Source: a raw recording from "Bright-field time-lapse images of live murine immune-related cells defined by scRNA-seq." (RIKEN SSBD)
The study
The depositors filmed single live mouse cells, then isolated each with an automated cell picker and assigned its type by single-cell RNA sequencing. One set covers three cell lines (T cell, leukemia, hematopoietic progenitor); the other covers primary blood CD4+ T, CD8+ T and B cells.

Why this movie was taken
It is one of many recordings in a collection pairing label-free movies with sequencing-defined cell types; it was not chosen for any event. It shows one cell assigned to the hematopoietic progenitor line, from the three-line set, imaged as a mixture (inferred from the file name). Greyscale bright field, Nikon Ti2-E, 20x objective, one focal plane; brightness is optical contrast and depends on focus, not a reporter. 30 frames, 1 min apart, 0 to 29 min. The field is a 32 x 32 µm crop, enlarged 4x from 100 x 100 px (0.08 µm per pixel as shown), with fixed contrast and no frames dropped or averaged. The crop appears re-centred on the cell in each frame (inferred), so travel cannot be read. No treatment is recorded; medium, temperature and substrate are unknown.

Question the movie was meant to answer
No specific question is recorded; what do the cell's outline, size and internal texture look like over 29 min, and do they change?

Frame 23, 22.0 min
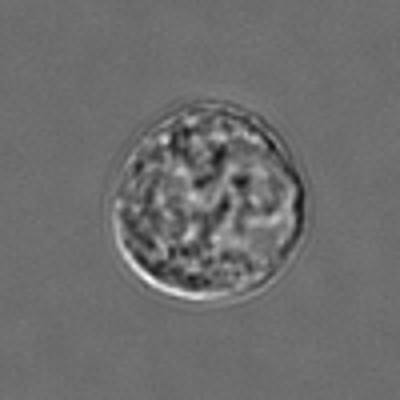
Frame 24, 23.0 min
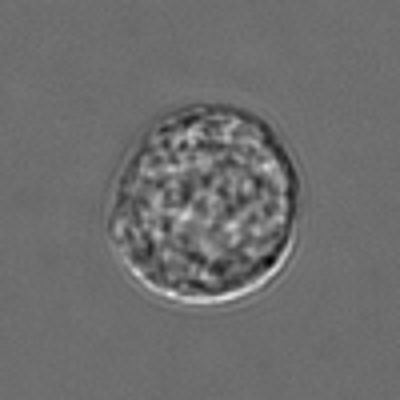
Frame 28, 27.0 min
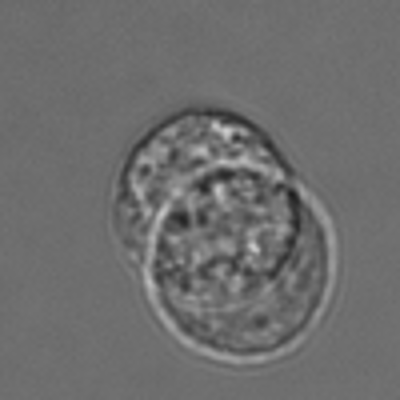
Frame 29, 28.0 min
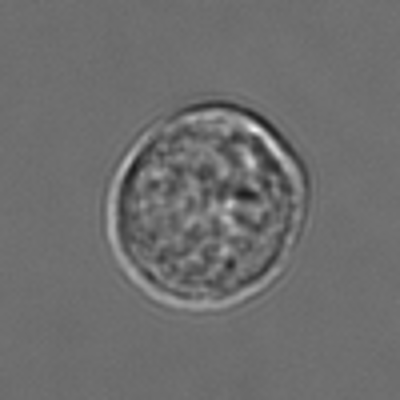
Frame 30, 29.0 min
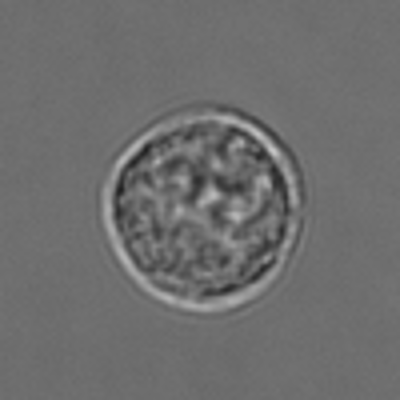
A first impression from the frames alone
An equal-sized round body slides out, back and out again along one bearing, then vanishes within a minute. Seen: the second outline is exposed on the same side at 24, 25, 26 and 27 min. Its offset goes from about 3-4 µm to a narrow crescent, then wider, then about 5-6 µm, and at 28 min one outline remains. Its fitted diameter stays near that of the cell (about 15-16 µm). Inference: an unrelated drifting cell need not keep one bearing or return almost concentrically. The motion could mean two stacked cells that are loosely stuck together or confined, a ghost tethered to the cell, or a giant bleb. A bleb fits poorly, because blebs widen as they grow. A double image of one cell moved during acquisition is also possible, but the two rims differ in contrast. The exposed part is nearly blank at 24 min and faintly granular at 27 min, so the body probably changed height.

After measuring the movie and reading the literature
The second round body looks like a double exposure
The pale second "cell" that seems to slide out from under one blood progenitor cell is probably the same cell caught twice, because these movie frames appear to mix two pictures taken at different moments, though the raw pictures are not available to prove it.

What cannot be tested comes first. The raw exposures and uncropped field are not available, and the one runnable test of whether both outlines are one cell, a copied texture at frame 28, was negative. My reading is therefore an inference about image formation, not a demonstration.

Seen: a second near-round outline at lower right in 4 of 4 frames, 25-28, 15-17 µm across. Not confirmed: it does not cleanly vanish, since 2 of 2 later frames still show a doubled edge, and its bearing turns from about 60-67° to 125-130°.

The first reader's biology, stuck cells, a tethered ghost or a bleb, is not needed. The second rim strengthens from 12.7 to 47.7 grey levels over frames 25-30 whatever its offset, while empty background noise falls from 1.61 to 1.17, a ratio of 0.72. A cell should not quieten empty medium; averaging two independent exposures does, to 0.71. The loss is nearly flat across spatial frequency, like a synthetic blend and unlike resampling. Rim height divided by the noise-derived weight is 120-126 in 4 of 6 frames, near a fully bright rim in another progenitor (104-118).

Measurements against: in 2 of 6 frames (25-26) that ratio is about twice too high. Weight errors of 17-25% make the close agreement elsewhere partly luck. Fixed corners show the noise drop clearly only from frame 28. The overlap texture fits neither model. Bright rims occur in some frames at plateau noise. plate4_4 frame 30 shows a faint arc without a noise change. The record says one focal plane.

Could averaging have produced it? Yes; that is the preferred explanation. The likeliest form is interpolation between focal planes taken one after another (untested). Re-centring of the crop could not by itself make two outlines.

Scope: the large second body is in 1 of 6 movies; the mixing signature is in 2 of 6 (the main movie and plate11_73), both progenitors. Three others are flat and one varies weakly. I claim nothing about the rest of the collection. A real second cell, with or without mixing, keeps about 12-15%.

No source paper was found. The nearest opened paper, PMC11621023, already describes motion artefacts from combining sequential exposures; a related picking platform records 21-plane stacks (PMC11081631). What remains is a caution: outline, rim and texture in these two movies may partly reflect mixing. Raw stacks or the acquisition script would settle it.

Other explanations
1. A real second cell, stacked, loosely stuck, or present in only one mixed exposure (about 12-15%). For: cell-sized outline; no texture copy at frame 28; the 25-26 mismatch. Against: by itself it does not explain the quieter background or a rim that grows whatever the offset. It can coexist with mixing, and the data do not exclude that.
2. One moving cell doubled within a single exposure at one focus (about 2%). Against: no texture copy, opposite rim signs, background noise change. Below weight 0.3 the copy test is marginal, so frame 25 is untested.
3. Giant bleb or tethered ghost (about 2%). Against: full cell size at first appearance; noise change unexplained. No dye or viability test exists.
4. Sub-pixel registration or blur lowering noise (about 1%). Against: flat noise spectrum. It would also not make a second outline.
5. Per-frame contrast rescaling (about 2%). Against: rim rises while noise falls, and global s.d. does not track noise (r = 0.05).

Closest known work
Nearest opened: PMC11621023 (Nat Methods 2024, passages): combining sequential exposures of moving live samples gives motion artefacts that mislead. Same principle; differs in using four-illumination phase contrast, structured illumination and rolling shutter, not bright-field focal planes. What is left as new is only a data-quality note for 2 of the 6 movies examined.
PMC11081631 (eLife 2024, passages opened): imaging-and-picking system, 20x, bright-field stacks of 21 planes at 1 µm. Shows that such platforms can record stacks; not shown to be this instrument; no ghost in the passages read.
PMC11109006 (passages opened): bright-field of mouse ILC2; no ghost in the passages read.
PMC6065389 (queried): no match for motion or interpolation.
PMC9872789 (abstract only): ghosting in exposure fusion, not microscopy.

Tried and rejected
Autocorrelation for copied texture: controls found at weights 0.3-0.5, marginal at 0.15; frame 28 negative. Overlap texture as evidence for mixing: withdrawn, since mixing also predicts 27, not 22.2. Ring search: frame 25 stands out (77 against 7-34 µm² in other main frames) but it misses overlapping doubles. Circle fit failed at frame 25. High-gain views saturated. Noise against core texture: 0.77 in plate11_73, 0.47 in main, 0.34 in plate6_63, -0.09 in plate11_22, -0.57 in plate4_4, -0.26 in plate7_54, so it is no general marker.

